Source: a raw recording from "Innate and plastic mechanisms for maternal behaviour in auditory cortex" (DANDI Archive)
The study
The authors imaged calcium in excitatory or inhibitory neurons of the auditory cortex of female mice during pure tones, pup distress calls and calls morphed to be faster or slower, to ask how much of the cortex's sensitivity to pup calls is innate and how pup experience and oxytocin shape it.

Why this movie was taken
It is one of many recordings, from a control group testing repeated exposure to calls under the microscope on three consecutive days without co-housing. The mouse is a pup-naive virgin female (C57BL/6), on day 1. Two-photon imaging in vivo of a calcium indicator (type not recorded) in excitatory neurons; a cell brightens as calcium rises with firing. Tempo-morphed pup calls were played (the session label includes 61f, listed as a prototypical call), but sound times are not stored, so brightness changes cannot be tied to a call. One grey panel, 0 to 58.62 s, 230 frames about 0.256 s apart, excerpted from raw frames 847-1080 of 2020. A running mean of 5 frames (1.3 s) and slight smoothing blur fast events; flickering grain is photon noise. Contrast is fixed; motion and bleaching are uncorrected. Scale not recorded; the picture may be rotated or mirrored. The clip was not chosen for its content and may be uneventful.

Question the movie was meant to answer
Which excitatory neurons, if any, change calcium while morphed pup calls are played to a naive female, and when?

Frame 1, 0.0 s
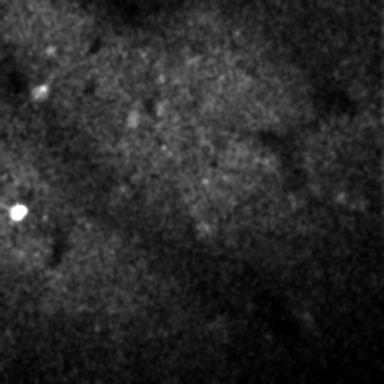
This is a patch of auditory cortex in an awake or anaesthetised (not stated) pup-naive female, where excitatory neurons carry a calcium indicator. When such a neuron fires, voltage-gated channels admit calcium, the indicator binds it and the cell brightens within a fraction of a second; pumps and buffers then clear the calcium over roughly a second, as known from other work. Sound reaches these cells through thalamic and local cortical input, held in check by inhibitory neurons that are not labelled here. The experiment asks which cells a pup call recruits, and at which tempo, before any maternal experience.

At this moment most of the network looks quiet. A diffuse, mottled glow comes from neuropil, the mesh of labelled dendrites and axons, and only a few cell bodies or small processes rise faintly above it. Dark gaps and bands through the glow are probably blood vessels or their shadows, while the dim flank may also have weaker expression. One compact cell is saturated, with a thin process leaving it, and a second is moderately bright. Either could be firing, but one frame cannot separate that from heavy indicator expression or chronically high calcium in an unhealthy cell. Fading would argue for activity; constancy would argue against it.

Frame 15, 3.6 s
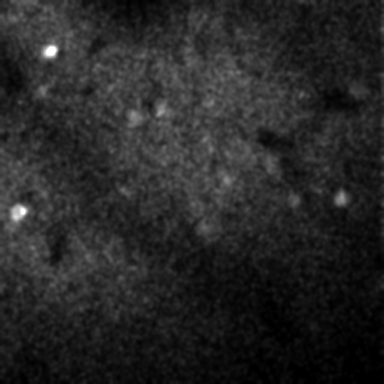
Individual excitatory neurons are firing at different times, rather than the patch responding as one. The cell that was dim beside the moderately bright one jumps to saturation between about 1.3 and 1.8 s and stays there to 3.6 s. An abrupt rise in one cell fits a burst of spikes opening calcium channels, and the plateau suggests continued firing or slow clearance by pumps and indicator.

Its moderately bright neighbour fades mostly between 0.5 and 1.3 s, and the saturated cell dims slowly until its interior is no longer uniformly clipped. Both declines favour falling calcium after earlier activity, and weaken the idea of purely static bright expression. Across the patch, a third neuron brightens more gradually from about 2.3 s, with a weaker rise in a cell beside it.

The neuropil shows no matching surge, so broad shared input looks unlikely. Sparse spontaneous firing or selective sound responses both remain possible; a small focus shift could contribute to the weaker changes.

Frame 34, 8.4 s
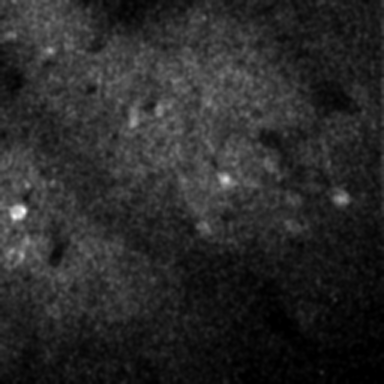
Activity passes from one excitatory neuron to others, mostly sparsely and out of step. The cell that jumped at 1.3-1.8 s holds its high calcium past 4 s, then falls to a faint spot by about 7 s, as expected when firing stops and pumps clear the calcium. Meanwhile a neuron near the middle of the patch rises steeply between 4.4 and 5.1 s, stays near saturation to 6.1 s, then declines. Its fast rise and slower fall fit a spike burst.

The cell that was saturated at the start dims to a faint ring by 5.1 s and recovers by 6.1-6.9 s, making fixed high calcium unlikely. The ring suggests indicator kept out of the nucleus, usual in healthy cells. The neuron across the patch also dips, but recovers later, around 8 s. A focus shift may contribute to these dips, though it fits poorly with the different recovery times.

From about 7.7 s the pattern changes: a ring-shaped neuron below the brightest cell, a small process above it and a cell near the isolated far-side neuron all begin to brighten together, and the neuropil around the brightest cell lifts slightly. That looks like the start of shared, local recruitment; whether a call drives it is unknown.

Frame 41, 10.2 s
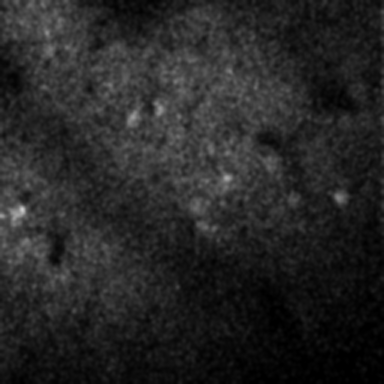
A small group of excitatory neurons and processes brightens and fades together, the first shared event here. The ring-shaped neuron below the brightest cell, small processes above it, a cell farther down the same flank and one near the isolated far-side neuron all peak around 8.7-9.0 s and have mostly faded by 10.2 s. The neuropil around the brightest cell lifts by several per cent with them. Only this subset changes, while the tissue stays put sideways and steady cells near the mid-patch hold their brightness, so calcium entry through common input explains it better than a moving focal plane. A brief depth shift is not excluded.

The mid-patch neuron keeps dimming about 4 s after its peak, longer than a single brief burst would usually leave, so it probably kept firing at a low rate or its indicator clears slowly.

The brightest cell holds near saturation to about 9.2 s, then dims by 10.2 s and its round outline becomes irregular. Calcium decay alone would not reshape a cell, so a slight change of depth may add to its fall. A call could have driven the group event, but so could spontaneous or movement-related activity.

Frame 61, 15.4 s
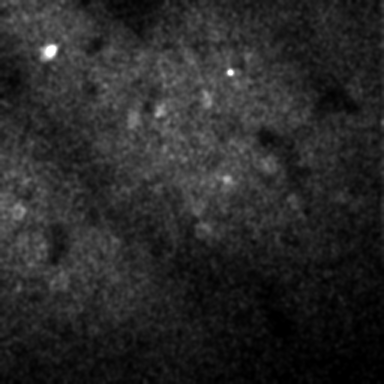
Activity returns to an excitatory neuron that fired earlier and spreads to others while two bright ones quieten, now without a shared surge. The neuron across the dark band from the mid-patch group, the one that burst at 1.3-1.8 s, rises from about 14.3 s and saturates by 15.4 s, probably with a second burst of spikes. Nearer the patch centre, an elongated cell brightens briefly around 14.3-14.8 s, then dims. A much smaller spot beyond it emerges at about 12.8 s and climbs to saturation. Its size suggests a dendrite cut in cross-section rather than a cell body, so the neuron it belongs to may lie outside this plane.

The formerly brightest cell regains its round outline and brightness by about 10.8-11.5 s, when a small process beside it at the field edge lights up too, then fades to a faint ring by 15.4 s. Because the ring persists as it dims, falling calcium is the better reading, again making permanently high calcium unlikely. The isolated neuron on the far side also fades gradually. Flat neuropil and staggered timing favour sparse, cell-by-cell firing in this stretch, whether spontaneous or sound-evoked.

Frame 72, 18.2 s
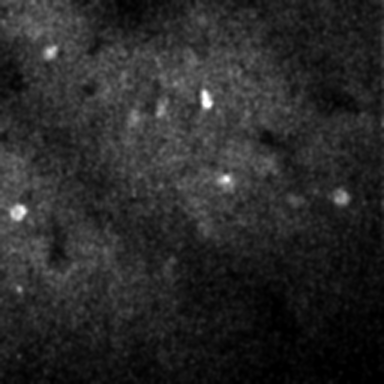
Calcium activity hands over again: one burst decays while several other excitatory neurons rise at staggered times. The elongated neuron that brightened briefly at 14.3-14.8 s is faint at 15.4 s, then climbs steeply and is saturated by about 16.9 s; the plateau to 18.2 s suggests repeated spikes or slow clearance. The cell that had faded to a ring brightens over the same period until its interior is partly filled, so permanently high calcium is now very unlikely. The neuron that saturated at 15.4 s fades over about 3 s, while the tiny spot is nearly gone by 16.4 s, as a thin dendrite clearing calcium quickly would be, or one slipping out of focus.

A second pair rises from about 17.2 s: the isolated far-side neuron and the mid-patch neuron that burst at 4.4-5.1 s, this time more weakly. Their overlap could reflect shared input or chance. The tissue moves little sideways while they rise, so calcium entry is the simpler reading. Neuropil still shows no broad surge, favouring sparse recruitment, with any link to a call unknown.

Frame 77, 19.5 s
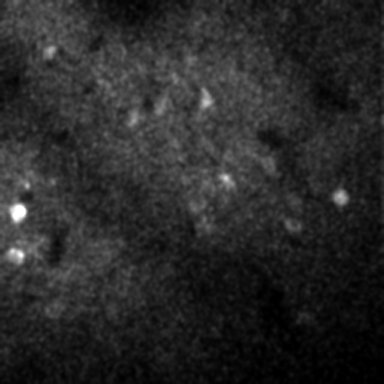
A group of excitatory neurons is recruited together again, the same set that brightened about 10 s earlier. The neuron below the brightest cell appears as a ring at 18.4 s and brightens unevenly to a peak near 19.2-19.5 s, while the brightest cell fills to saturation by 18.9 s. Small processes above it, a cell farther down the same flank and the ring-shaped neuron near the isolated far-side cell rise within the same second. The neuropil of that flank rises by about a tenth, so this is a shared, local surge.

The same members changing in the same direction twice, with the tissue nearly still until 19.2 s and other cells steady, favours calcium entry through common input over a focus shift, although the plane may also have moved slightly in depth. Filling of the brightest cell fits strong calcium entry, with clipping probably hiding its nucleus.

The elongated neuron dims mostly between 18.4 and 18.9 s, through calcium clearance or some loss of focus. The tissue starts to slide sideways only about 19.5 s, so movement could accompany or follow the surge. A call, or the animal's own movement, could drive it.

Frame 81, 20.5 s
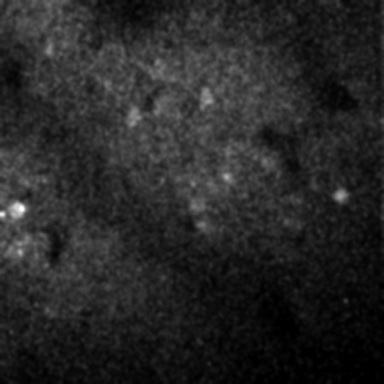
The shared surge ends, and the tissue moves just after it. The neuron below the brightest cell loses its bright patches mostly between 19.5 and 20.2 s, leaving a small spot in a dim surround, and the small processes above, the cell farther down the flank and the ring-shaped neuron near the isolated cell fade with it. The fall takes about a second, like the previous one near 9-10 s, so pumps clearing calcium after a common burst can account for it.

The tissue also slides sideways, reaching about a tenth of a cell width by 20.5 s, and fine neuropil detail changes then. Because the slide begins after the group had peaked, it cannot explain their appearance, but it may hasten their loss. The animal may have moved in connection with the surge.

The brightest cell slips below saturation and its interior turns uneven, so it may be losing calcium, focus or both. A small process lights up beside it at the field edge from 20.0 s, as one did about 2 s after the earlier group event. The isolated cell dims only slightly.

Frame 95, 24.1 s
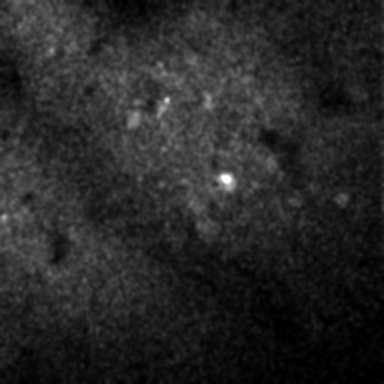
Excitatory neurons keep firing sparsely, and the clearest new event is another burst in the mid-patch neuron that was active at 4.4-5.1 s and again, weakly, around 18 s. A small spot of signal there stays weak until 22.8 s, then climbs to saturation by 24.1 s and fills a compact cell body. Neighbouring neuropil stays flat, so calcium entry during repeated spikes explains this better than a focus shift.

Earlier, two neurons further up the patch brighten together, peak around 22.3-22.8 s and largely fade by 23.6 s; one is the elongated cell that burst by 16.9 s. Their shared timing could mean common input, but a nearby neuron barely changes, so any such input is selective. The tissue is sliding back to its place over this time, so a slight depth change remains possible. Between them, a process gains a bright tip from 22.8 s. A tiny spot lights by 21.0 s and is gone by 22.3 s, probably a dendrite or axon segment.

The formerly brightest cell fades mostly from 21.0 to 22.8 s and leaves no clear ring, unlike its earlier dimming, so loss of focus may add to falling calcium. The isolated cell dims more gradually.

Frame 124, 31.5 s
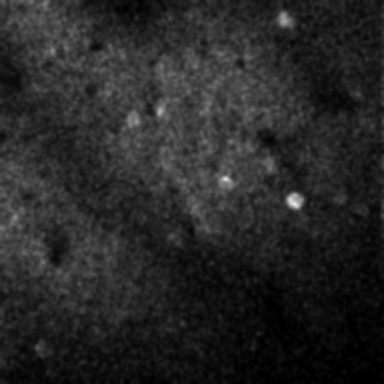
Calcium bursts pass from the mid-patch neuron to excitatory neurons farther out, still without a neuropil surge. The mid-patch neuron fills its whole cell body by 25.3 s, then decays over about 6 s to a faint spot, longer than one brief burst usually leaves, so it probably kept firing at a falling rate.

A far-side neuron inward of the isolated cell, faint until 27.6 s, is bright by 28.9 s, dips at 30.2 s and brightens again by 31.5 s. The process with the bright tip brightens at 28.9 s and fades by about 30.5 s while the cells beside it hold steady. Local calcium entry into a thin process fits that, though so fine a structure is also sensitive to small depth shifts.

A ring-shaped neuron low at the opposite margin appears by 28.9 s and dims by 31.5 s, while another in the dim flank, at the upper edge, brightens from 30.2 s. The formerly brightest cell rises only weakly, near 29.7 s, and the cell below it barely changes, so the group that surged near 9 and 19 s shows at most a faint echo. The staggered timing otherwise favours sparse firing, spontaneous or call-evoked.

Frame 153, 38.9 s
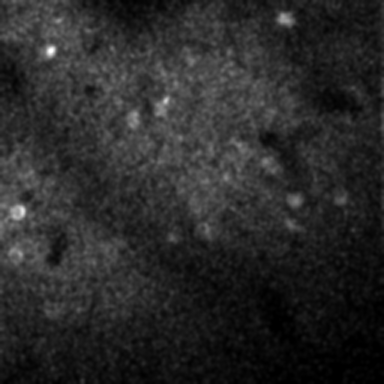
One excitatory neuron fires a strong burst while the earlier bursts run down. This is the upper-flank neuron that burst at 1.3-1.8 and 15.4 s: it stays weak until 34.0 s, is bright by 35.3 s and fully saturated at 36.3 s, then shrinks toward a small bright spot by 38.9 s. That size of rise, with flat neuropil around it, fits calcium entry during repeated spikes and then clearance. Meanwhile the far-side neuron falls mostly between 32.2 and 34.0 s to a low plateau, and the mid-patch neuron's last signal fades.

The formerly brightest cell, at the margin, rises alone at 35.3 s and is faint again by 37.6 s. The low ring-shaped neuron reappears weakly at about the same time, then fades, whereas the upper-edge neuron stays visible throughout.

By 38.9 s the margin cell brightens again as a ring and a second ring emerges below it, with the ring-shaped neuron near the isolated far-side cell. These are members of the group that surged near 9 and 19 s, so a further shared recruitment is probably starting, and the neuropil of their flank is lifting with them.

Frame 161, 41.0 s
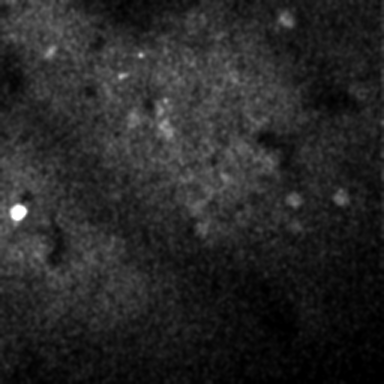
The margin neuron fires a strong burst as part of a third shared recruitment. Its hollow cell body fills between 38.9 and 39.7 s and stays saturated to 41.0 s, which suggests continued firing or slow clearance; clipping may hide a still-dark nucleus. This is the early brightest cell, so its long fall and return make permanently high calcium unlikely.

The ring below it, small processes above, the cell farther down the flank and the ring-shaped neuron near the isolated far-side cell all peak around 39.4-39.7 s and mostly fade by 41.0 s, and the flank neuropil rises by about a tenth. This is the set that peaked near 9.0 and 19.2 s; the new peak comes about 20.5 s after the last, twice the earlier 10.2 s spacing. The tissue hardly moves sideways this time. In other work depth shifts of a few microns change somatic signals relatively little and small synaptic boutons much more (PMC7318612), so common input fits the cell bodies better than drift, though the fine processes could owe something to it.

Two tiny processes elsewhere light up near 41.0 s, after the surge. The neuron that burst at 36.3 s dims further, consistent with clearance. Regular spacing is what repeated sounds would produce, but their times are unknown.

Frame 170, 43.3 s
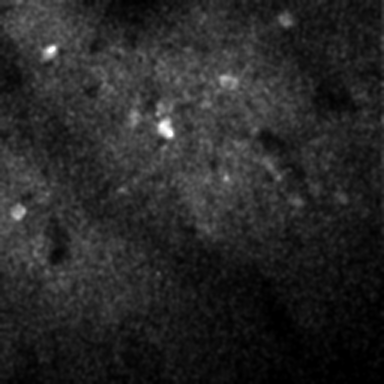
The margin neuron's burst ends and it clears its calcium, while a few excitatory neurons elsewhere begin to rise at nearly the same time. The margin cell slips out of saturation from about 41.5 s and fades steadily to a moderate level by 43.3 s. Its outline and position are kept, so pumps clearing calcium after firing fit better than loss of focus.

In the cluster by the mid-patch dark gap, one neuron stays modest until 42.5 s, then saturates by 43.0-43.3 s, probably from a spike burst. The upper-flank neuron that burst at 36.3 s brightens over the same second, and a ring-shaped cell body emerges across the patch from it, beyond the cluster, by 43.0 s. Shared input could recruit all three. A thin process beside the far-side vessel appears then too, newly active or brought in by a slight drift that could also affect the ring. The tiny processes had already vanished by 42.0 s, and the two far-side neurons dim gradually. With no neuropil surge, any shared drive looks selective; whether a call caused it is unknown.

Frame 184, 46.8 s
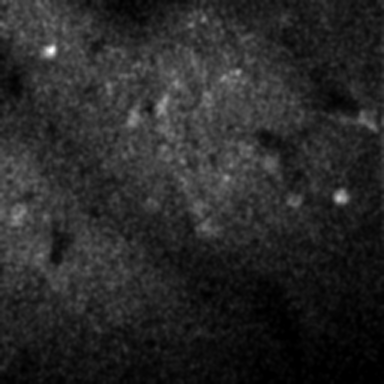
The cluster neuron's burst ends and the activity hands over to the isolated far-side neuron beyond the vessel. The cluster cell stays saturated to 43.8 s, drops steeply by 44.5 s and then fades into the neuropil by 46.8 s, as expected when firing stops and pumps clear the calcium. The ring-shaped cell that emerged at 43.0 s fills and peaks near 44 s, then falls in the same second, so these two may have shared a brief input. The process beside the far-side vessel is lost then as well, and a small drift could add to these falls. The isolated neuron begins rising between 43.8 and 44.5 s and stays compact and bright to 46.8 s; it keeps brightening afterwards, which favours spiking.

The bright tip of the process above the cluster cell peaks around 45.1-45.6 s and fades by 46.8 s. It has brightened several times since 22.8 s while the cell body beside it stayed steady, which suggests repeated local calcium entry, or a fine structure moving in and out of focus. The margin cell fades to a faint ring, in keeping with clearance from a cytoplasm that excludes the nucleus. The upper-flank neuron dims more slowly. A branching process appears by the vessel shadow only at 46.8 s, newly active or newly in plane. Neuropil shows no surge.

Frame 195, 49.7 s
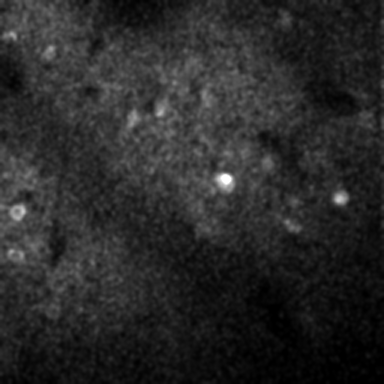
The mid-patch neuron fires another strong burst, the same cell that burst near 5 and 24 s. It is barely above the neuropil until 48.1 s, has a bright core by 48.6 s and is saturated from 49.1 to 49.7 s, with signal spreading through its cell body. Neighbouring neuropil and cells barely change during the rise, so calcium entry during repeated spikes explains it much better than drift. Its returns are irregularly spaced, which suggests intermittent firing, spontaneous or call-evoked.

The isolated far-side neuron stays bright, so it probably keeps firing or clears calcium slowly. The upper-flank neuron fades, mostly by 47.9 s, as expected when firing ends, and the branching process by the vessel shadow dims.

At 49.7 s the margin cell and the one below it light up as rings, together with the process in the upper flank and the ring-shaped neuron near the isolated cell. These are the members of the group that surged near 9, 19 and 39.5 s, and the flank neuropil rises slightly with them. Recurrence of the same set about 10 s after the last surge favours common input over scattered drift, although a recurrent small movement could mimic part of it.

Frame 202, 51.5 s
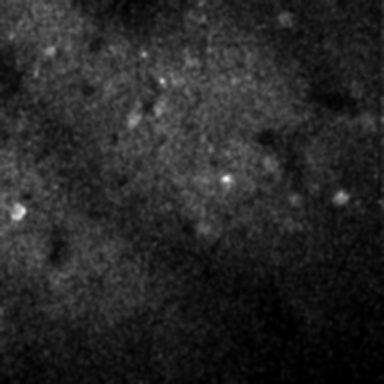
The mid-patch neuron's burst ends while the margin neuron completes a fourth shared recruitment. The mid-patch cell stays saturated to about 50.2 s, then its glowing body contracts to a small spot by 50.7-51.5 s, as calcium clears. It falls sooner than after its 24 s burst, probably because this burst was shorter.

The margin neuron brightens from a ring at 49.7 s to near saturation by 50.2-50.7 s and is still bright at 51.5 s, consistent with spiking. The ring below it, the upper-flank process and the ring-shaped neuron near the isolated cell peak around 49.9 s and mostly fade by 51.2 s. The set last peaked near 39.7 s, again 10.2 s before. Sideways movement is negligible and other cells hold steady, so repeated common input explains the group best; a small depth movement repeating with it cannot be ruled out. Such timing could come from regularly played sounds, or from movements that sounds evoke.

Two tiny processes then appear beyond the mid-patch pair, much as two did after the 39.7 s surge. The isolated far-side neuron dims slowly. Apart from the margin flank, neuropil shows no surge.

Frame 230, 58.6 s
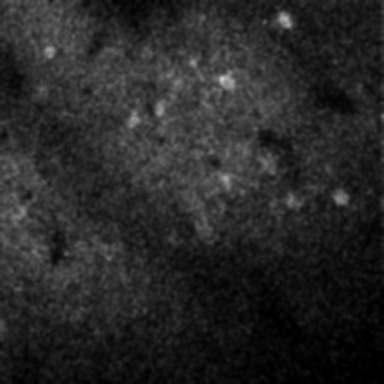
Sparse, staggered activity continues to the end of the clip, with one late rise in the cell that lit as a ring near 43-44 s, across the patch from the upper flank. It is indistinguishable from neuropil at 57.3 s and a bright, compact cell body by 58.6 s. Its size and speed fit a second spike burst; a thin process with a small bright end appears next to it at the same time and may be its dendrite. The neuron inward of the isolated far-side cell brightens slightly too, so a small focus change may contribute.

The margin neuron loses most of its signal by 52.7 s and then stays faint, as expected when calcium clears after a burst. A small cell bordering the dark band brightens to a peak near 53.2 s. The mid-patch neuron fades until about 56 s, flickers up at 57.3 s and falls back, perhaps a small repeat burst. An isolated neuron at the upper edge nearly disappears at 53.8 s, brightens at 55.0 s, dips and rises again by 58.6 s, suggesting intermittent firing. The isolated far-side neuron stays fairly bright but dips near 52 and 58 s, and it was faint earlier, so intermittent or sustained firing fits better than chronically high calcium.

No neuropil surge occurs in this stretch, and no call can be linked to any cell.

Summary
Excitatory neurons in auditory cortex integrate thalamic and local input, and in other work firing admits calcium that pumps then clear. Here two patterns overlap. Single cells fire strong bursts out of step: the upper-flank neuron near 1.6, 14.6, 35.3 and 43.2 s; the mid-patch (central) neuron near 4.6, 23.7 and 48.6 s, and more weakly near 18 s; an elongated neuron by 16.9 s; a cluster neuron at 43.0 s. Two different far-side cells are active: one peaks near 32 s, while the isolated one rises at 2.3 and 17.2 s and stays mostly bright from 44.5 s. Besides these, one set of neurons and processes around the margin neuron, plus a cell near the isolated one, brightens together at 9.0, 19.2, 39.7 and 49.9 s, with a faint echo near 29.7 s. The flank neuropil rises by about 4-12% each time. The tissue barely moves sideways during these rises; the one clear slide, at 20.5 s, follows a surge. I was therefore too ready to call these changes drift, and wrong that neuropil never surges.

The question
The movie answers this partly. It shows which neurons change calcium and when, but not whether calls cause it. The best candidates for a sound response are the margin group, whose surges fall on a 10.2 s spacing with one slot nearly empty. Repeated call playback could produce that, and a weak slot could be a less effective tempo, but both are guesses without sound times. The mid-patch, upper-flank and cluster neurons change just as convincingly, but at irregular times. Most of the patch stays near baseline. A clip from the same mouse during the same kind of calls shows no clear 10.2 s repeat, so the rhythm is not general, and one naive animal cannot show what is innate.

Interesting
1. The margin group recurs with the same members at multiples of 10.2 s. It could be a sound-driven ensemble, or follow movement: in mouse visual cortex, small body movements predict sound-evoked activity (PMC9905016). A small repeated depth shift is a weaker alternative, because steady cells stay steady. I am confident of the recurrence, moderately of a calcium origin, and not of the cause. Sound times, a calcium-insensitive marker and video would test it.

2. The mid-patch neuron bursts at least three times and the upper-flank neuron four times, off the group's rhythm. This could mean spontaneous firing or tuning to particular morphs. I am fairly sure of the repeats, not of the cause. Comparing with silent periods would test it.

3. Some signals outlast a single brief burst: the mid-patch neuron decays over about 6 s after 25 s, and the isolated far-side neuron stays mostly bright for about 14 s. Prolonged firing or slow calcium clearance could explain both. The isolated cell's faintness near 16 and 34 s makes chronically high calcium unlikely. Moderate confidence; test with cell-attached recording during imaging.

